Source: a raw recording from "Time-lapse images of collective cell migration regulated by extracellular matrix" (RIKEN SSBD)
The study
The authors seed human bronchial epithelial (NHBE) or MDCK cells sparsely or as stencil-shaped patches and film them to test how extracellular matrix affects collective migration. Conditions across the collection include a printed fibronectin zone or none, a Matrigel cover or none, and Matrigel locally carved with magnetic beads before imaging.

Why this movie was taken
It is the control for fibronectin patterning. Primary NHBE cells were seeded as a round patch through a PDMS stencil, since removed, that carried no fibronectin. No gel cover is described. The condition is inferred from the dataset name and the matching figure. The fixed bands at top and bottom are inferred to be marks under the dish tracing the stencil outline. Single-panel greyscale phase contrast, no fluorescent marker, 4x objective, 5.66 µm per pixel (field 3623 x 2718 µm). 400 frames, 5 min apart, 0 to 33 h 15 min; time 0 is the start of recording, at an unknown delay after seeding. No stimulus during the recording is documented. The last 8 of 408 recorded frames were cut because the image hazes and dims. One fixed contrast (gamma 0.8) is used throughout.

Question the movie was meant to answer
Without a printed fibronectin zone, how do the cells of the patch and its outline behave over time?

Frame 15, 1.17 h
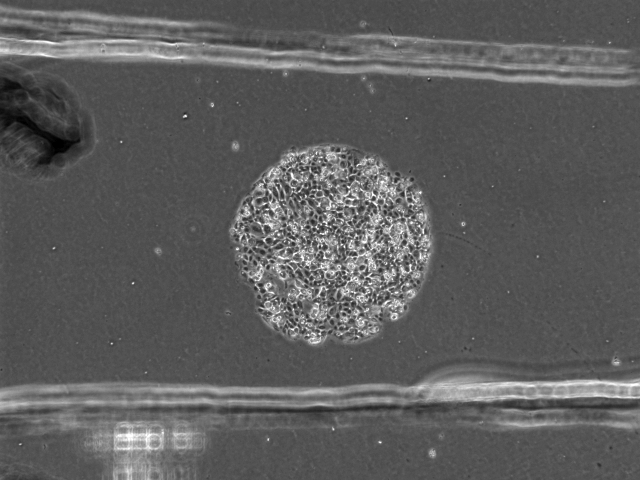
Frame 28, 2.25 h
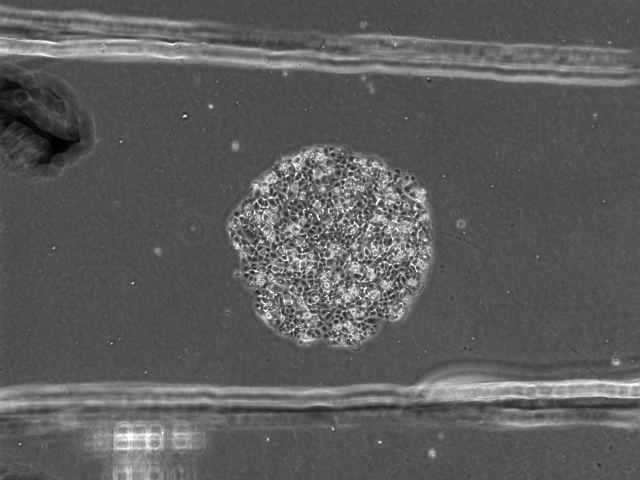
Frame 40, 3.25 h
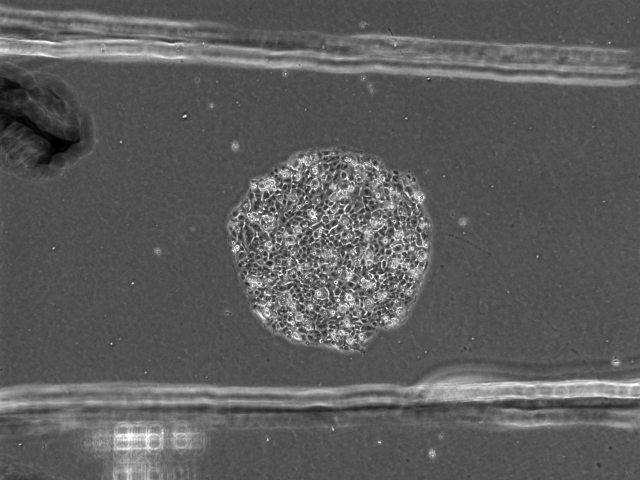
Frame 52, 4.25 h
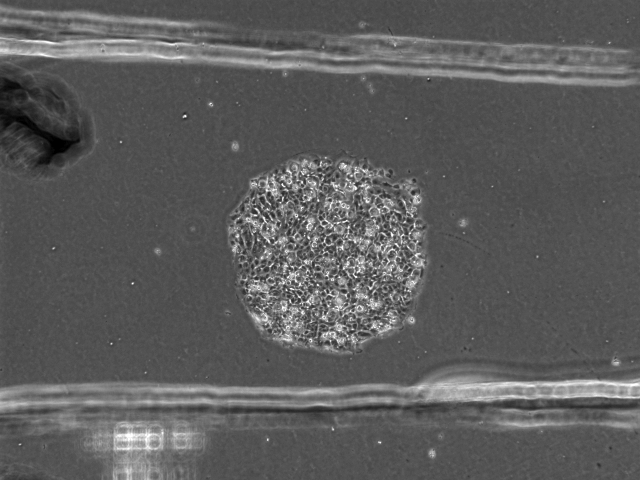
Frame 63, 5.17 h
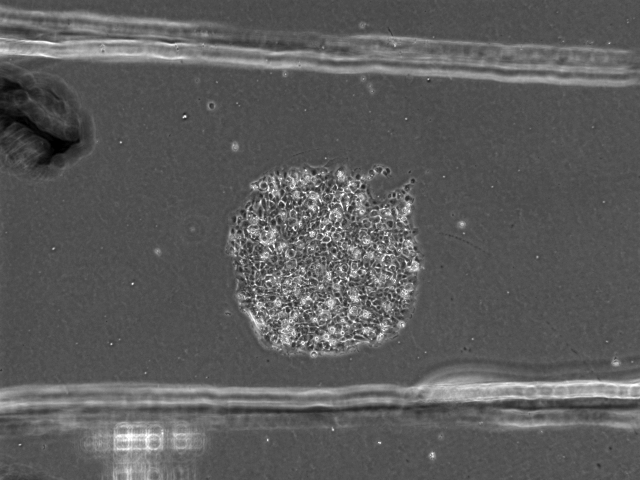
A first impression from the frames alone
A round patch on nominally uniform substrate breaks symmetry and travels as one body before it spreads. Seen: the upper and far rims draw in while the lower hole-side flank advances. The notes put the centre shift at about 220 µm by 8-9 h, with area only about a tenth below its peak. Established: in other epithelia, finite clusters can move directionally on adhesive or stiffness gradients, and active-wetting models allow spontaneous motion near the balance of contractility and adhesion. Inference: the patch may sit near that balance because ligand is sparse. A graded adsorbed layer, uneven seeding or flow left by stencil removal could also set the direction. The notes mention similar travel in a patterned patch, so missing fibronectin cannot be the sole cause.

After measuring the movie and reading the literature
Round airway cell patch travels before spreading outward
A round patch of human airway cells about 1.2 mm wide first flowed in one shared direction, moving its centre about 0.2 mm in eight to nine hours while part of its rear edge tore away from cells that stayed stuck, and only then began to spread outward on all sides.

What cannot be tested comes first: no inhibitor, polarity marker, traction map, rotated dish or replicate of this condition exists here, so cause and heading are inference.

What is seen. A round patch of primary bronchial cells, about 1.2 mm across, moves bodily down and left before it spreads. Its outline centre shifts about 220 µm by 8.5 h, about 210 µm after stage drift; the upper rim retreats up to 266 µm and the lower-left rim advances about 250 µm. Area falls about 7% from its 3 h peak. The tissue itself flows: polar order rises from 0.53 to 0.93 in about 3 h at 50-55 µm/h, then falls to 0.32 by 10 h as the flow becomes divergent. The interior already moves at 18-24 µm/h along the later heading in the first 2 h, while the outline centre is still. At one rear site the sheet tears and leaves anchored cells. Drift, averaging and display do not explain this: marks moved 6-8 µm, known shifts are recovered, and the same measure reads 0.29 later in the movie.

Counts. Whole-patch travel: 2 of 2 round patches, 2 of 3 movies. The fibronectin-patterned patch moved 385 µm in 16 h with order up to 0.95, but while enlarging by half, so travel before spreading is 1 of 2. The large irregular patch had order 0.11-0.35. Lack of fibronectin is not required.

Explanation (about 50%). Transient flocking, as in growth-factor-stimulated keratinocytes and primary bronchial cultures. Two tests did not help it. An apparent core-first start was largely a background artefact and is absent in the second patch. Patch-sized discs in the large sheet have median order of only 0.49-0.72, so small size alone does not give 0.93; boundary, density, time since release or an outside cue must add to it. An external gradient (about 25%) stays open: the headings are opposite but lie on nearly one axis. Uneven seeding fits the control marginally and the fibronectin patch not at all. The cited active-wetting model gives no net displacement on a uniform substrate.

Source. The paper says cells in this control 'easily crossed the boundary' and reports a Matrigel-covered triangle whose cells gathered in one corner; travel of round uncovered patches is not mentioned in the passages read. This is a new setting for a known phenomenon, with a caution: crossing one mark may reflect patch travel. Decisive tests: replicate patches in rotated dishes, an EGFR inhibitor, and graded patch sizes.

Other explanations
1. External gradient (uneven adsorbed ligand, flow at stencil removal, dish or stage gradient), about 25% as driver; it could also only bias a flock's heading. For: headings 239 and 56 deg lie on nearly one image axis; order in the round patches exceeds that of most same-sized discs in Fig1e. Against: headings are opposite. Loose objects did not stream (median 0), but most are attached, so flow is weakly tested; ligand is untested.
2. Uneven seeding or hole, about 15% as main driver. For: at frame 1 bright piled cells lie toward 54 deg, almost opposite the 239 deg travel, marginally above a shuffled null (4.42 against 4.02 px); the hole lies lower left. Against: the dipole turns to 5 deg by 1 h; the hole is closed by about 1-1.5 h, before the fast phase; the fibronectin patch has no initial dipole (0.14 against null 5.39 px) and travels further.
3. Symmetry breaking at the active-wetting balance (the first reader's proposal), about 10%. For: 7% contraction while travelling. Against: the model opened gives no net displacement on a uniform substrate (PMC8786814), though it ties polarity to the boundary and so cannot exclude spontaneous motion in other models; the fibronectin patch travels while enlarging.
4. Field drift, focus, splice: excluded as cause; marks moved at most about 8 µm up to 8.7 h.

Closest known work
Nearest: PMC12866692 (opened, passages): EGF or amphiregulin induces sustained flocking in primary bronchial ALI cultures. Same: airway epithelium, common-direction flow. Differs: ALI culture with ligand added; no free patch in the passages read. Left as new: the same kind of order carrying a whole free-edged patch, then dissolving into spreading (travel 2 of 2 round patches; that sequence 1 of 2).
PMC6131553 (opened, passages): serum/EGF-triggered coordinated migration of confluent HaCaT sheets, millimetre cohorts, Vicsek-like alignment. Differs: keratinocytes, confluent wells.
PMC11023523 (opened, passages): polar order grows by vortex-antivortex annihilation in 7 mm wells. Differs: confined by walls, no free travel. Defects were not mapped here.
PMC8786814 (opened, passages): theory of clusters on stiffness gradients; no net displacement when uniform.
PMC4831833 (opened, passages): MCF7 and MDCK stencil shapes; the MCF7 circle moves out radially. Differs: no whole-patch travel in the passages read.
From memory only, searched and not retrieved: 'running spheroids', aggregates moving spontaneously on uniform substrates.

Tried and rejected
Core-first motion: reported from a check, then re-measured with windows free of background; the lead shrank to 23 against 18 µm/h and is absent or reversed in the fibronectin patch at 2-6 h. Dropped.
Size-matched order in Fig1e: 1.15 mm discs median 0.49-0.72, maximum 0.93; does not support 'small patch, so one domain' on its own.
First mask merged with the lower mark after about 7.5 h; redone. Integer-pixel PIV replaced by subpixel, drift-corrected PIV, validated on known shifts.
Averaging or display: averaging over several frame pairs cannot create a common heading from random flow, since the same measure gives 0.29 later and 0.11-0.35 in Fig1e. Fixed contrast and cropping do not move a centroid against fixed marks. The cut last 8 frames lie far outside this interval.
Seeding asymmetry: marginal in main, absent in the fibronectin patch. Sector cell counts unreliable, not used. Loose-object streaming: none, weak test. 10 searches used; checks returned nothing on cell islands or moving aggregates.

